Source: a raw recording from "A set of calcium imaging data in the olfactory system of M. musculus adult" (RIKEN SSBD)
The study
In vivo two-photon GCaMP imaging (Olympus FV1000) at several levels of the adult mouse olfactory system, comparing activity during nasal airflow (natural breathing, artificial sniffing or continuous flow) and during odors at several dilutions.

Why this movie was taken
It is one trial of a concentration series that also holds acetophenone trials, other guaiacol dilutions and a blank. The mouse is living and tracheotomized. The strip lies in the olfactory bulb; the GCaMP3 signal is inferred to come from mitral/tufted cell dendrites in glomeruli. The odor, guaiacol 1:900, is inferred from the file label. Artificial sniffing runs at one cycle per 0.6 s (inferred). Odor onset is not recorded; about 55 s is inferred from sampled trials of the series, and the end is not given. Both panels show the same 493 x 24 µm strip (0.66 µm per pixel, enlarged 3x). Top: fluorescence in gray, lightly smoothed. Bottom: dF/F against the mean of 48-53 s, 4 µm blur: black no change, red +30%, yellow +80%, white +150% or more, blue -25%, cyan -50%. Each of 208 frames averages 3 scans, 0.105 s apart, covering 48.0-69.8 s of a 73 s recording. Detector offset is not subtracted; motion and bleaching are not corrected.

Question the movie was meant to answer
Does fluorescence along the strip change during the trial, and if so where, when and in which direction, including with the sniff cycle?

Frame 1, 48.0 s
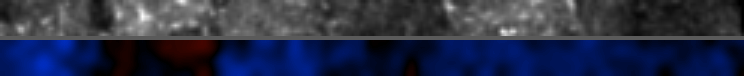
The strip crosses the glomerular layer of a living mouse's olfactory bulb, where axons of olfactory sensory neurons expressing the same receptor converge on mitral and tufted cell dendrites. In such a glomerulus, transmitter from the axons depolarizes the dendrites, calcium enters, and GCaMP3 brightens. Periglomerular and short-axon cells inhibit the same circuit, so calcium can also fall below its resting level. The sensory neurons are known from other work to respond to airflow pressure as well as odor, so the artificial sniff, about every 0.6 s, may pace some glomeruli even in clean air. The trial asks how guaiacol changes that activity.

The bulb is now probably in its pre-odor state. Two broad patches of bright, granular neuropil, separated by dimmer tissue, are probably glomeruli, though resting brightness reflects indicator level as much as activity. Dendritic calcium is not uniform: most of the strip lies modestly below its own 48–53 s mean, most clearly near one end, while the neighboring bright glomerulus lies slightly above. That would fit glomeruli caught at different phases of a sniff-locked or slower rhythm, but tissue movement or noise could also contribute, and one frame cannot establish a rhythm.

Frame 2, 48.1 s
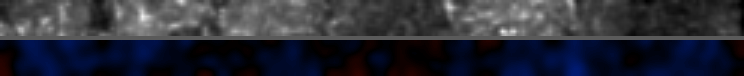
The bulb is probably on the upstroke of a swing, as a sniff would produce. Calcium signal along most of the strip climbs back toward its 48–53 s mean within a tenth of a second: near-end neuropil goes from about 12% to 4% below it, and the neuropil beyond the bright glomerulus next to the dark gap from about 10% to 2% below. That glomerulus moves the other way, from about 2% above its mean to 3% below. Airflow-driven input could lift dendritic calcium this quickly, since the interval is about a sixth of a cycle.

These regional changes are well above their noise, which is under 1%. GCaMP3 can follow a fall of this size: in an acetophenone trial of the same series it dims with a time constant of about 0.36 s. Bright spots keep their places, which argues against a sideways shift. One glomerulus may therefore be losing drive, or being inhibited, while its neighbors gain it, but a single step cannot establish a rhythm.

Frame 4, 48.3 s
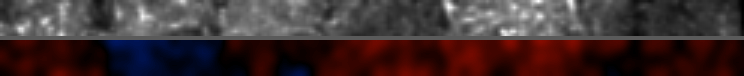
Dendritic calcium has probably risen together across much of the strip, as expected if an artificial sniff has just driven the sensory axons. Within the first tenth of a second most of the tissue moves from below its 48–53 s mean to above it. The rise then strengthens in the bright, granular glomerulus in the far half of the strip, to about 10%. About 0.2 s of rise fits the upstroke of a 0.6 s cycle.

One stretch of bright neuropil does not join in: it sits about 4–5% below its mean, continuing the fall that began at 48.1 s, and its edges match the dark gap and dim border that bound it. That match to anatomy suggests a separate glomerulus, driven at a later phase or briefly inhibited. In other work, inhaling clean air suppresses a minority of tufted cells and even some sensory inputs (PMC6597857). Bright spots hold their places, arguing against sideways movement; a small shift in depth could brighten tissue widely, but would not readily dim one bounded glomerulus. The pattern must recur with later sniffs to count as sniff-locked.

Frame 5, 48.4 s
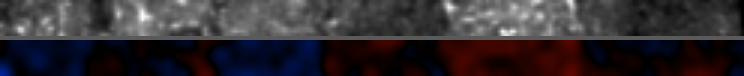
The swing is probably turning over, with dendritic calcium lingering longest in the bright glomerulus in the far half of the strip. That glomerulus is still about 6% above its 48–53 s mean, down from 10%, and its signal now ends close to the borders of its neuropil. This is what a sniff-driven input confined to one receptor's axons would produce, and GCaMP3's decay helps hold the signal up between frames.

Elsewhere the changes reverse. Near-end neuropil and the stretch beyond the glomerulus beside the dark gap fall from about 5% and 2% above their means to 3–4% below, while that glomerulus comes back from about 4% below to its mean. GCaMP3 can report this: in an acetophenone trial of the same series, it lost about a quarter of its excess fluorescence in each tenth of a second once drive stopped. Fading airflow drive is therefore a sufficient explanation, and the opposed glomerulus remains a candidate for local inhibition or a later phase. Whether it rises as its neighbors bottom out will test that.

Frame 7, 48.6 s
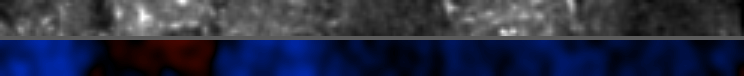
The glomeruli now look as if they are cycling with the artificial sniff, one of them opposite to the rest. Dendritic calcium has fallen below its 48–53 s mean along most of the strip, by about 12% at the near end and 4–6% in the far half, while the bright glomerulus next to the dark gap has risen a few percent above its own. That nearly repeats the pattern of 48.0 s, one 0.6 s cycle earlier. This glomerulus was also the stretch that stayed low when its neighbors rose at 48.3 s.

The fall is slightly staggered: the near end and the neuropil just beyond this glomerulus drop first, and the far glomerulus follows about a tenth of a second later. A lag of one frame is too small to assign to receptor-specific airflow timing; the half-cycle opposition is the clear difference, and inhibition or withdrawal of tonic input during the sniff could set it. The fall is within GCaMP3's measured speed, and bright spots stay in place, so movement is not required. One repeat is suggestive; further cycles must confirm it.

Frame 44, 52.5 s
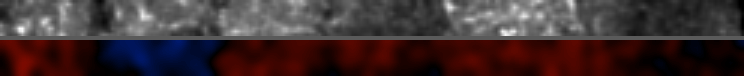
The bulb has probably stayed in its pre-odor state, with a steady sniff-paced alternation and no sustained rise in any glomerulus. The swing repeats every 0.60 s: about 10% either side of the 48–53 s mean at the near end, 5–8% in most other neuropil. The glomerulus beside the dark gap moves about 4% the opposite way on every cycle, falling below its mean at 52.5 s as the others rise. The dim far end adds one isolated bump, about 13% at 51.9 s.

Airflow probably drives this, since the blank trial shows the same 0.60 s period and the same opposition. Movement is a poor explanation: sideways shift is below a fifth of a micrometer and the fine texture brightens and dims without changing. In the series' acetophenone trial, the opposing glomerulus loses nearly four-fifths of its swing while its brightness falls by barely a tenth, which calcium can do and rocking tissue cannot easily do. Its opposition probably reflects input or spiking that the sniff suppresses, but the movie does not show whether axons or local inhibition cause it.

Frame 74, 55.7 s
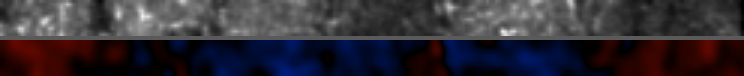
The glomeruli have probably begun to diverge from their pre-odor pattern, about when guaiacol is inferred to arrive, but no glomerulus yet shows a sustained rise. The 0.6 s alternation continues, and the glomerulus beside the dark gap still runs opposite. What differs is how far each one swings. Near-end neuropil climbs from an ordinary trough about 10% below its 48–53 s mean to about 17% above at 55.5 s, twice its level at 52.5 s, then falls again. The dim far end reaches about 10% and is still 6% up at 55.7 s. The bright far glomerulus, about 8% above its mean at 52.5 s, no longer climbs above it, averaging about 7% below over this cycle. The glomerulus beside the gap dips to 8% below, about twice its usual trough.

A first odor-bearing sniff could add drive to some receptor channels while periglomerular and short-axon cells inhibit others. However, the near end also jumps in the blank trial, at about 55.7–55.8 s, so the change of gas stream or residual odor could supply part of its rise. Only persistence over later cycles would separate these.

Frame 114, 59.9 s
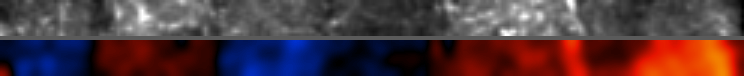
Guaiacol has probably now recruited a subset of glomeruli and suppressed others. The dim far end rises abruptly from about 56.0 s, reaches 44% above its 48–53 s mean by 56.2 s, and then holds a plateau with sniff ripple, about 24–46% in the latest cycle. Its low resting signal did not mean a lack of input: its sensory axons probably carry a guaiacol-sensitive receptor, and GCaMP3 decay fuses successive inputs. The bright far glomerulus creeps up more weakly, to 2–16%.

Near-end neuropil also surged, to about 40% at 56.1 s, but sank to its mean within about 2 s and now averages some 5% below. A similar onset surge appears in the blank trial, so it is not proof of a guaiacol response; adaptation or inhibition could have cut it short.

The neuropil beyond the glomerulus beside the dark gap has stayed about 10% below its mean since 56.5 s, its sniff swing roughly halved, with borders that match the anatomy. Periglomerular or short-axon inhibition could silence its airflow-driven activity. Its bounded loss of swing makes tissue movement an unlikely cause.

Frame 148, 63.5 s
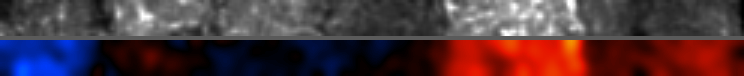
The bulb has probably passed from odor response to after-response. At about 61.5 s the near end jumps briefly to 21% above its 48–53 s mean and the dim far end surges to 70%, its highest. Strong responses in other odor trials of the series collapse from about 61.3 s, so odor supply probably stops then. The far end fades over the next 2 s, to about 16% by 63.5 s.

Three other changes date from this moment. The neuropil beyond the glomerulus beside the dark gap, held about 10% below its mean for some 6 s, returns to its mean and regains its swing, as if inhibition had lifted. Near-end neuropil drops to about 9–19% below its mean, up to the dark gap. The bright far glomerulus climbs fastest now, from about 5–21% in the cycle at 60.4 s to 18–37% at 62–63.4 s, with sharp borders. A peak after the presumed odor end suggests release from inhibition or slow odor clearance rather than growing drive. Inhibition of the near end is plausible; its source is not shown.

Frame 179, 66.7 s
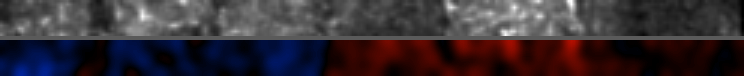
The after-response is now probably subsiding and the sniff-period alternation is showing through again. The bright far glomerulus, about 20–37% above its 48–53 s mean over a cycle at 63.5 s, falls to about 5–7% at the trough and reaches only about 18% at the peak. Its axons are probably releasing less transmitter, or inhibition is returning, so calcium no longer builds up from sniff to sniff. Clearance of guaiacol could do this, since supply probably stopped near 61.3 s; receptor adaptation could add to it. The dim far end, after peaks of about 25% near 64.5 s, has sunk to 2–15%.

Near-end neuropil reached 20% below its mean at 65.3 s but now swings between about 14% below and its mean, so its suppression is easing as the far glomerulus weakens. That pairing need not be causal: in the 1:100 guaiacol trial the near end recovers while the far glomerulus stays about 30% raised. The glomerulus beside the dark gap runs opposite to its neighbors, as before odor and in the blank trial, so its rhythm does not need guaiacol.

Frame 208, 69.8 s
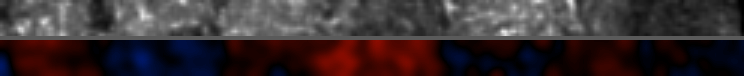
The far glomerulus's response has probably ended, leaving the sniff-period rhythm. Its dendritic calcium, which still peaked about 18% above the 48–53 s mean at 66.7 s, now swings only slightly either side of that mean, and the dim far end makes only small excursions. Drive from their receptor axons no longer outlasts a sniff, which fits clearance of odor whose supply probably stopped several seconds ago.

The dim neuropil just before the far glomerulus stays slightly raised, averaging about 5% with peaks of 11–12%. It has sharp borders, and in the 1:100 guaiacol trial it is strongly excited, so it is probably a separate, less sensitive glomerulus; whether this faint late rise is odor-related is uncertain.

Near-end neuropil again climbs about 5% above its mean and dips about 13% each cycle, close to its pre-odor swing. Its tonic suppression has therefore largely lifted, with a cycle average still about 5% low, and the remaining dips are ordinary sniff troughs rather than inhibition driven by the far glomerulus. The glomerulus beside the dark gap still runs opposite.

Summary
In each glomerulus, sensory axons sharing one receptor excite mitral and tufted dendrites, whose calcium GCaMP3 reports, while local interneurons inhibit the circuit. Before odor (48–55 s), glomeruli swung about 5–10% around their mean every 0.60 s, nearly in step, while the one beside the dark gap opposed them by about 4% on every cycle. The blank trial shows the same rhythm, so airflow rather than odor probably drives it.

Guaiacol then probably recruited the dim far end, which rose abruptly from about 56.0 s and held a rippling plateau averaging about 40%. Near-end neuropil surged to 40% at 56.1 s and was back at its mean about 2 s later. The neuropil beyond the glomerulus beside the dark gap was held about 10% below its mean from about 56 to 61.6 s. At about 61.5 s, probably when odor stopped, the far end peaked at 70% and then fell, the near end jumped briefly and then sank 10–20%, and the suppressed stretch recovered. The bright far glomerulus peaked only afterwards, at 35–37% (62–63.4 s). These changes had nearly gone by 69.8 s.

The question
The movie answers this well for location, timing and direction. The far end is raised from 56.0 s to about 63 s, the bright far glomerulus slowly from about 57 s and mainly after odor, and one stretch is lowered for the odor period. The near end rises, returns, then is lowered from 62 to about 67 s.

Coupling to the sniff is strongly supported by the constant 0.60 s period, though no sniff trace is shown. Movement is a poor explanation: sideways shift stays below about 0.1 µm (s.d.), texture is unchanged between bright and dim phases, and the swing shrinks much more than brightness when a glomerulus is suppressed. GCaMP3 is fast enough, falling with a time constant of about 0.36 s at odor end in another trial.

The far-end rise is about 2% on average in the blank and 25%, 42% and 63% at guaiacol 1:8100, 1:900 and 1:100, so guaiacol is very probably its cause. The near-end onset surge also occurs in the blank and cannot be credited to guaiacol. Valve times are unrecorded, and each condition was examined in one trial.

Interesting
1. The bright far glomerulus peaks after the presumed odor end, and in the 1:100 trial it is likewise higher after odor than during it. Release from inhibition or slow clearance of guaiacol from the mucus could explain this. I am sure of the order, unsure of the cause. Measured odor concentration with axonal calcium imaging would separate them.

2. The glomerulus beside the dark gap opposes its neighbors in all 36 cycles and in the blank. Clean-air inhalation suppresses some tufted cells and sensory inputs in other work (PMC6597857). I am fairly sure it is neural, because its swing nearly vanishes in the acetophenone trial with little change in brightness. Stopping the sniff, and imaging its axons, would show whether the suppression starts in the nose or the bulb.

3. Near-end neuropil sinks below its mean just after odor. It does so also after guaiacol 1:100, but not in the blank or at 1:8100. Post-odor inhibition or loss of tonic input could explain it. The far glomerulus is an unlikely sole source, since at 1:100 the near end recovers while that glomerulus stays raised. Local GABA-receptor block and axonal imaging would test it.

